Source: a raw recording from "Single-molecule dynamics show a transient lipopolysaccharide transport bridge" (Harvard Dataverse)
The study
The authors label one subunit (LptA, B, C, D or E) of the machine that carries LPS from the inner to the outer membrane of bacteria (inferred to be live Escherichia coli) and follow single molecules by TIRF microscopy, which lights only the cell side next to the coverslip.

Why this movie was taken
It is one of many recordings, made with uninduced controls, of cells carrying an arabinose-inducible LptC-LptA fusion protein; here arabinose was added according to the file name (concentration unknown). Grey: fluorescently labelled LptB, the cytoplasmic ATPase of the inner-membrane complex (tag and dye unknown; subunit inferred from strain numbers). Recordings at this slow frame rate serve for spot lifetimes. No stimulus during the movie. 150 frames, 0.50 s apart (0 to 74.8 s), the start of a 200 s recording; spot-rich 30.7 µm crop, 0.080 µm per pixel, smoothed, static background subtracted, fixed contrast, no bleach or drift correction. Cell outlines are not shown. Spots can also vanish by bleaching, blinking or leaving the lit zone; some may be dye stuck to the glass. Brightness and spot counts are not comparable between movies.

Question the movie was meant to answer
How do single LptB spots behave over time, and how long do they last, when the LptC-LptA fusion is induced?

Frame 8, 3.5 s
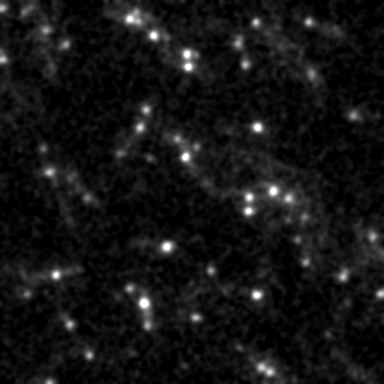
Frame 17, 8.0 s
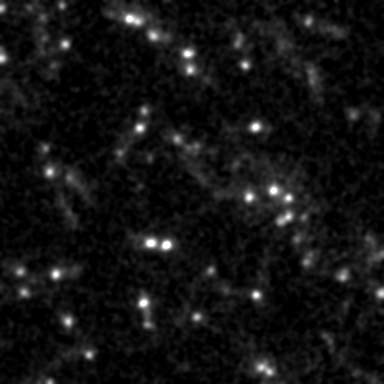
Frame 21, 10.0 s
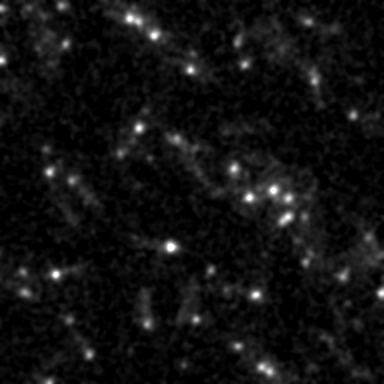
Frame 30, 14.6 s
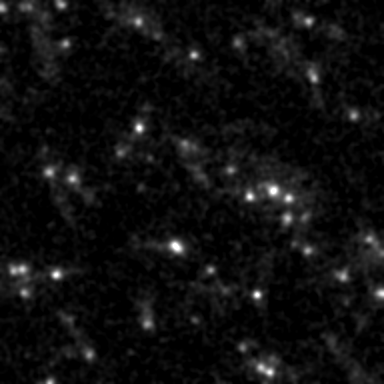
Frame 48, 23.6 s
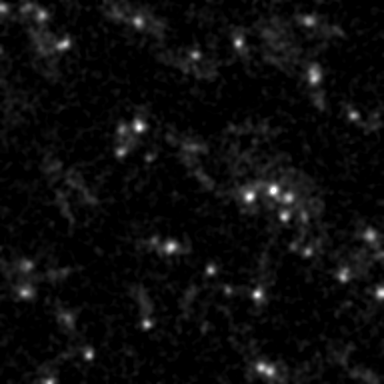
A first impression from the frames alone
One small site on a streak catches LptB about five times in 75 s, usually only briefly. Seen: LptB is compact at nearly the same place at about 2-4 s, 29.6 s, 41-43 s, 52-54 s and 68-75 s. By eye the positions agree within roughly 0.2-0.3 µm. Between visits only the streak is visible, for about 10 s or more in the longer gaps. The summary found no excess reuse after 10 s empty, so this site is a counterexample the pooled count may have diluted. Inference: a lasting weak trap, such as a bridge or bridge cluster that keeps losing its inner-membrane partner, or a bend in the membrane that slows or concentrates LptB. The mobile pool persists, so different molecules could take turns. The site was picked after seeing the movie, so chance needs testing.

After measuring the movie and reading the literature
One spot near a cell end keeps relighting
In one bacterium, all five bright LptB spots seen on its streak in 75 seconds lit up within the same third of a micrometre near what looks like a cell end, but the movie cannot tell fresh molecules landing there from one molecule flickering or dipping out of view, and such a site is only modestly unusual.

Two limits come first. The test that would decide the cause, whether the same or different molecules return, cannot be run on these frames. And once one allows for picking the best of many sites, five visits is only modestly unusual: P=0.012-0.031 in this movie, while 0 of 5 other movies exceed their own haze model.

LptB is the cytoplasmic ATPase of the LPS transport machine. Moving freely it smears into a streak; held, it forms a compact spot. The first reader saw a spot reappear at one place. That is correct: 5 of 5 holds on this streak fall there, in frames 3-12, 58-60, 82-87, 105-109 and 136-150, with empty gaps of about 8 to 22 s. Their mean positions fit within 0.30 um. Nothing was held elsewhere on the streak, although the site carries 23% of its haze (kymograph). For this streak alone, haze-weighted landings would cluster so tightly about once in 10^5, a figure that ignores the picking.

The cause is untested. The spot wanders 0.1-0.2 um within each visit, as much as visits differ from one another. The steadiest reference spots stay within 0.03 um, but many other holds wander as much as this one. If molecules were taken from the visible mobile pool, haze elsewhere should fall by about 2.5-7. It changes by -0.19 with SD 0.85 after correcting for the spot's tail (uncorrected). This leans towards one resident object that goes dark or leaves the lit zone, but assumes brightness and depth, is weak for slow diffusion and lacks a real positive control. Nine of 75 immobile spots also vanish for at least 5 s and return in place. Against a single steady emitter, the last visit dims to about a third and then brightens three- to fourfold: depth movement or a second molecule would do this.

Sites with four or more visits occur in 4 of 5 other movies, including both uninduced ones, at numbers chance can give. Pooled returns exceed chance in this movie for 5 s but not 10 s gaps. The fusion's role cannot be judged.

The source paper could not be opened; only its record was read. Nearest opened work shows that dyes cycling over seconds mimic clusters, and that in live E. coli this depends on the dye; the dye here is unknown. I confirm the recurrence in one cell, leave the trap unproven, and rank it below a confined object that comes and goes from view. If that is right (inference), such sites would count one object several times in lifetime tables.

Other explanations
1. Lasting weak trap (bridge or bridges) catching successive LptB molecules, about 20%. For: exclusive site, changes within a frame or two, rise in the last visit. Against: no haze loss on arrival; wander 0.1-0.2 um, unlike a point anchor; no LptA/LptD label. 2. Geometry at the cell end (curvature, overlap with the meeting streak, closer contact with glass), about 17%. For: location. Against: haze barely raised. Not excluded. 3. Chance after picking, about 15%: P=0.012-0.031 in this movie, not significant over six. 4. Dye stuck on glass and blinking, about 3%: wander exceeds the steadiest fixed spots. 5. Drift, splice or display artefact: no support.

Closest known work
Nearest opened: PMC7536177 (passages): single dyes and fluorescent proteins cycle on and off over seconds and create false clusters; same confusion, different fluorophores, not LptB. PMC11301680 (passages): in live E. coli TMR switches repeatedly while JFX650 does not; different protein. PMC12498426 (passages): cites the source for bridge lifetime; no site reuse in those passages. PMC10794137 (passages) and PMC13742822 (abstract): structures, no live tracking seen. PMC8727689: search abstract only. PMC10842706 (Tork et al. 2023): not readable. Left as new: only this one example of 5 of 5 LptB holds at one site of a cell; no mechanism.

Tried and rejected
Drift, splicing, fixed dim object. Pooled reuse, two radii and two gaps. Picking-corrected most-visited-site test: weak in the main movie, negative in 5 of 5 others. Pooled haze test: start near zero in most movies, end about -0.5 of a molecule; bleaching and tails confound it. Tail-corrected haze test on the focal cell: null. A check's isolated-spot profile was centred wrongly and is discarded. Excerpting: 8-bit, smoothed, 2x-enlarged frames cannot create recurrence at one place, but clip brightness; the 75 s, spot-rich crop and 0.5 s frames favour finding such a site, hide brief holds, and could turn fast motion into haze. TIRF's projection can make depth movement look like loss and return. Frames 75-200 s unavailable.

